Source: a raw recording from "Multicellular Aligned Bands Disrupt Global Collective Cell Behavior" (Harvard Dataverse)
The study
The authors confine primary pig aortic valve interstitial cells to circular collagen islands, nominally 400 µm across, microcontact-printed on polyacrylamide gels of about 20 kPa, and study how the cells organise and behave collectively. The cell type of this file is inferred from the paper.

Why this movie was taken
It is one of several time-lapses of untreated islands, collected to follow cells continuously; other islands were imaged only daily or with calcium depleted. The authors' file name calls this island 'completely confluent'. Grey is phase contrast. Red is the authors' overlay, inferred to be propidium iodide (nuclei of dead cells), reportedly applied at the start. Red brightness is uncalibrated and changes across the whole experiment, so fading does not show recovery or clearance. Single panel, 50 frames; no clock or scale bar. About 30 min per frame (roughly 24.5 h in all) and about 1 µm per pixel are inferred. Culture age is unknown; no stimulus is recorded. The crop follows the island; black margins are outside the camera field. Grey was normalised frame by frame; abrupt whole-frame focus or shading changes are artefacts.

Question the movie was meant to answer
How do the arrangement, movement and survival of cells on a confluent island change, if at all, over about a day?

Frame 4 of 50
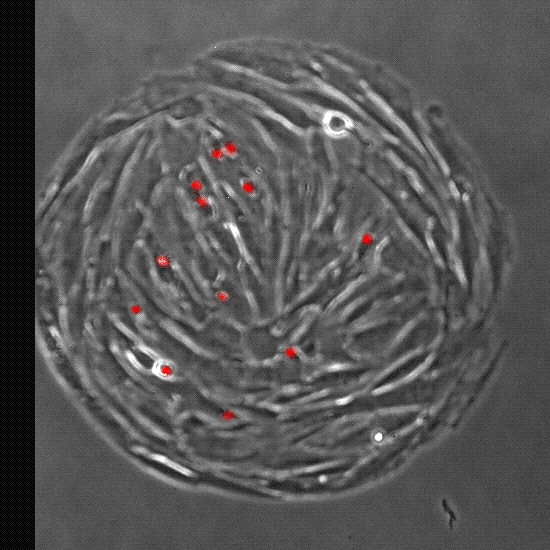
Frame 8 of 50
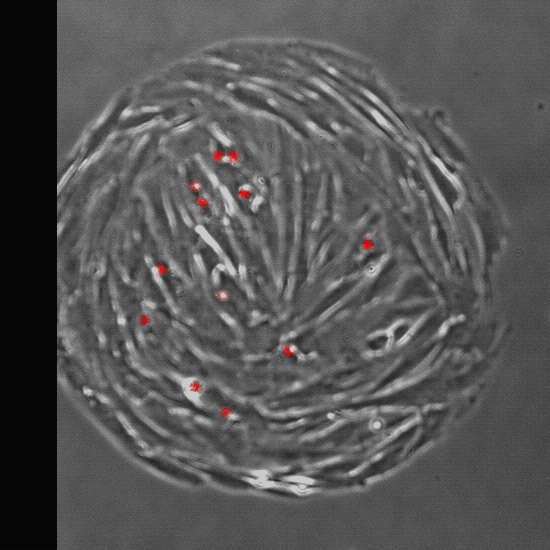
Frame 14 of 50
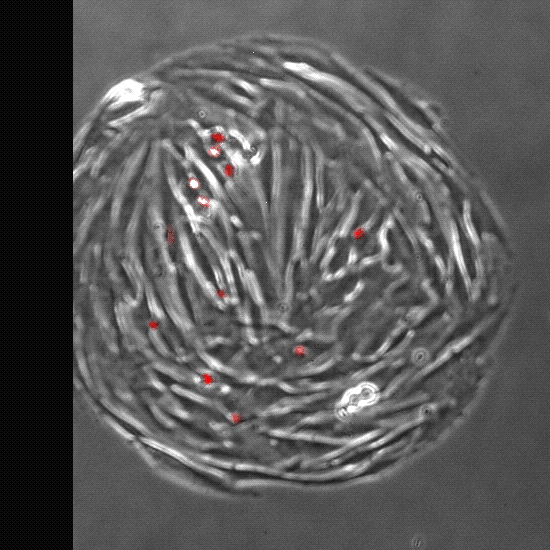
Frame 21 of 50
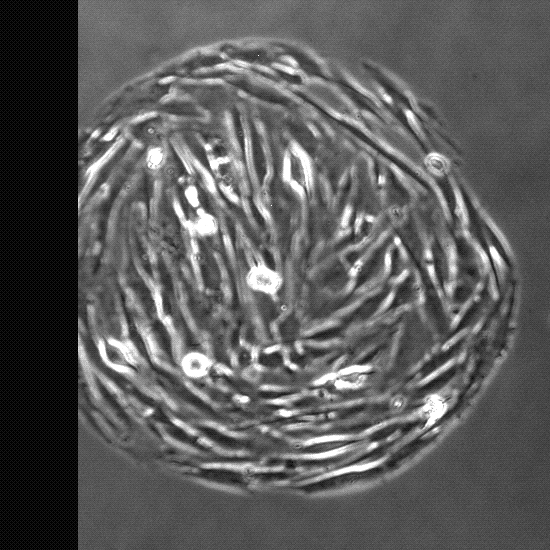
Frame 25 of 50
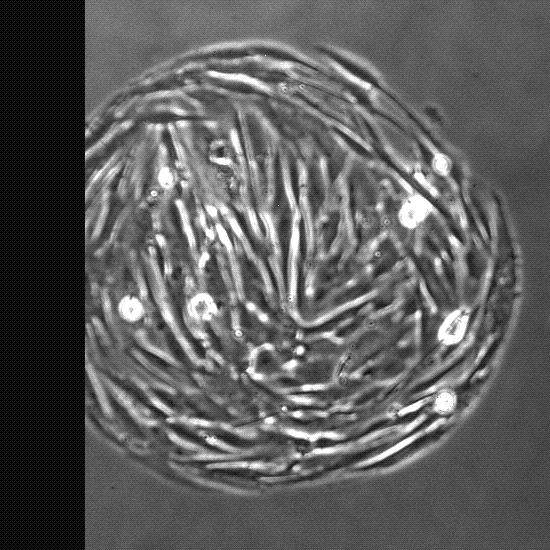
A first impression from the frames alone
Two dead nuclei in the same domain slide in opposite directions along the alignment axis, roughly doubling their separation. From frame 1 to 10 the two labelled nuclei stay about an eighth of the island diameter apart. Over the next roughly 3.5 h the upper one slides up the domain and the lower one down it, until they are about a quarter of the diameter apart, while the right-interior dead nucleus stays put. Stage drift cannot produce opposite motion. Dead nuclei are passive tracers, so living neighbours must have carried them. Two readings are open: bundles sliding antiparallel in adjacent lanes, or the domain extending along its own axis (extensile stress, or probable divisions pushing cells along it). The upper nucleus becomes elongated and dimmer as it moves, so local strain may be high. Earlier notes recorded only one of these slides, not the pairing.

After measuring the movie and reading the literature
Two dead nuclei part, then drift partly back
In a crowded patch of aligned heart-valve cells, two stained dead nuclei slid in opposite directions for about three hours until their spacing doubled, then began to come back; the patch did not stretch as a whole, and one nucleus slipped past the visible cells around it, so what moved that one is not known.

One test came out against the simple story: the visible cells around the upper nucleus do not move with it. A hidden carrier is therefore inferred, not shown.

The separation itself is real, but it is one pair of 23 in this movie, and the largest of 68 pairs in four. Two dead nuclei in the left interior stay 54-56 px apart in frames 2-10, separate to 122 px by frame 16, about 0.12 to 0.26 of the island diameter, then come back to 103 px by frame 19. Three other interior nuclei keep their spacings within about 5 px, so drift and recentring cannot produce it. The upper nucleus also becomes elongated and dims more than the others.

The domain did not simply stretch. The pair lies in different lanes, 34 px apart across the cell axis. Of twelve labelled nuclei, three moved up, three down and six moved under 10 px; five of the six movers then partly returned. Position along the axis explains 16% of displacement. One mover's link is uncertain where two nuclei pass close together.

Was it a stream of living cells? Around the lower nucleus, masked texture moves down too, but more slowly than the nucleus. Around the upper one, 2 of 90 valid narrow windows matched its fast steps, although the same method recovered artificial 8-px lanes in 62 of 63. A kinked cell touching it stays put while it slides by. So the claim that living neighbours carried both nuclei is supported for one of two, and only in part. A rounding cell about 65 px away appears just as the upper nucleus starts moving; a local push is therefore a live rival, and my earlier statement to the contrary was wrong. Loose debris moved out of plane is another, since one focal plane can make overlap look like slip.

Smaller opposed separations were confirmed by eye in two of three other islands, one at the rim and one in the interior; slip was not tested there.

I favour cell-scale movements in opposite directions along a shared axis, at about 60%. The mechanism is untested. Back-and-forth axial motion with reversals about every two hours is known in dense neural progenitors (PMC11923915); what is left as new is its appearance in dead nuclei on a valve-cell island, and one nucleus slipping past its neighbours. The source paper could not be read. Nuclear-labelled living cells with optical sections would settle the carrier.

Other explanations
1) Local push or pull from a rounding or dividing cell: about 12%. For: a bright rounding cell lies about 65 px right of A at frames 11-12, exactly when A starts to move, more lie right of A in frames 15-17 and above B at frame 18. My earlier statement that A moved before nearby rounding was wrong. Against: nucleus R1, also close to it, stays still.
2) Coherent multicellular antiparallel streams: about 10%. For: opposite motion in neighbouring lanes, file motion at B, unmasked velocities better correlated along the axis at 16 px (0.18-0.52, frames 8-18) than across (-0.15 to 0.27). Against: no upward file at A; lateral correlations near zero; no stable lanes.
3) A is loosely attached debris on or under the layer, displaced passively out of plane: about 9%. For: slip past visible texture, dimming, stretching. Against: the motion follows roughly the cell axis (-40.5 px along, 10.8 px across).
4) Uniform axial extension (extensile stress, division pressure): about 7%. For: the pair does part along the axis. Against: axial strain changes sign, -0.013 to +0.017 per frame in frames 10-16 (unmasked); R2 0.16 for tracers; partial return.
5) Tracking, drift or label swap: about 2%. Against: static references, continuous spots.

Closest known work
Nearest, PMC11923915 (opened, passages read): dense neural progenitor cells align as nematics and shuttle along the long axis with stochastic reversals about every two hours, tracked by live nuclei. Same: axial back-and-forth motion in a dense aligned layer, similar time scale. Differs: cell type, ratchet channels, living nuclei. Left as new: only that dead nuclei in a valve-cell island show it, and that one slips past visible neighbours.
PMC9120158 (opened, passages read): antiparallel endothelial streams 100-150 um wide on microgrooves. Differs: wide, lasting, coherent streams.
PMC11459176 (not opened, abstract): simulated intercellular friction and shear-aligning flows.
PMC10019763 (not opened, abstract): crisscross multilayering of myoblasts; relevant only if A was carried in another layer.
Duclos et al. 2018 and Kawaguchi et al. 2017 seen only as citations.

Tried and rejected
Square-window velocimetry and unmasked narrow-lane velocimetry seemed to match the nuclei in their own lanes, but the red overlay leaves dark holes in the green channel that the correlation follows; repeated with red masked. In the first synthetic control (93% and 89% recovered) the lane was about 15 px wide at half height, not 18 as I wrote, and lacked the forward-backward filter; a check repeats it with the filter and an 8-px lane. The wider 13-px matching window recovers only 26 of 58 such thin lanes, so only the narrow 7-px window tests them. Windows matching neither edge nor score limits were discarded: 64 of 175 real narrow windows. A check failed on a missing key, rerun as a check. Faint red in frames 26-50 cannot be linked across frames 21-25.
Processing: raw data are a cropped, recentred, contrast-normalised overlay in one focal plane. Recentring cannot move two nuclei oppositely. Single-plane imaging could hide a carrier or make overlap look like slip, and focus blur in frames 6-25 weakens thin cells.

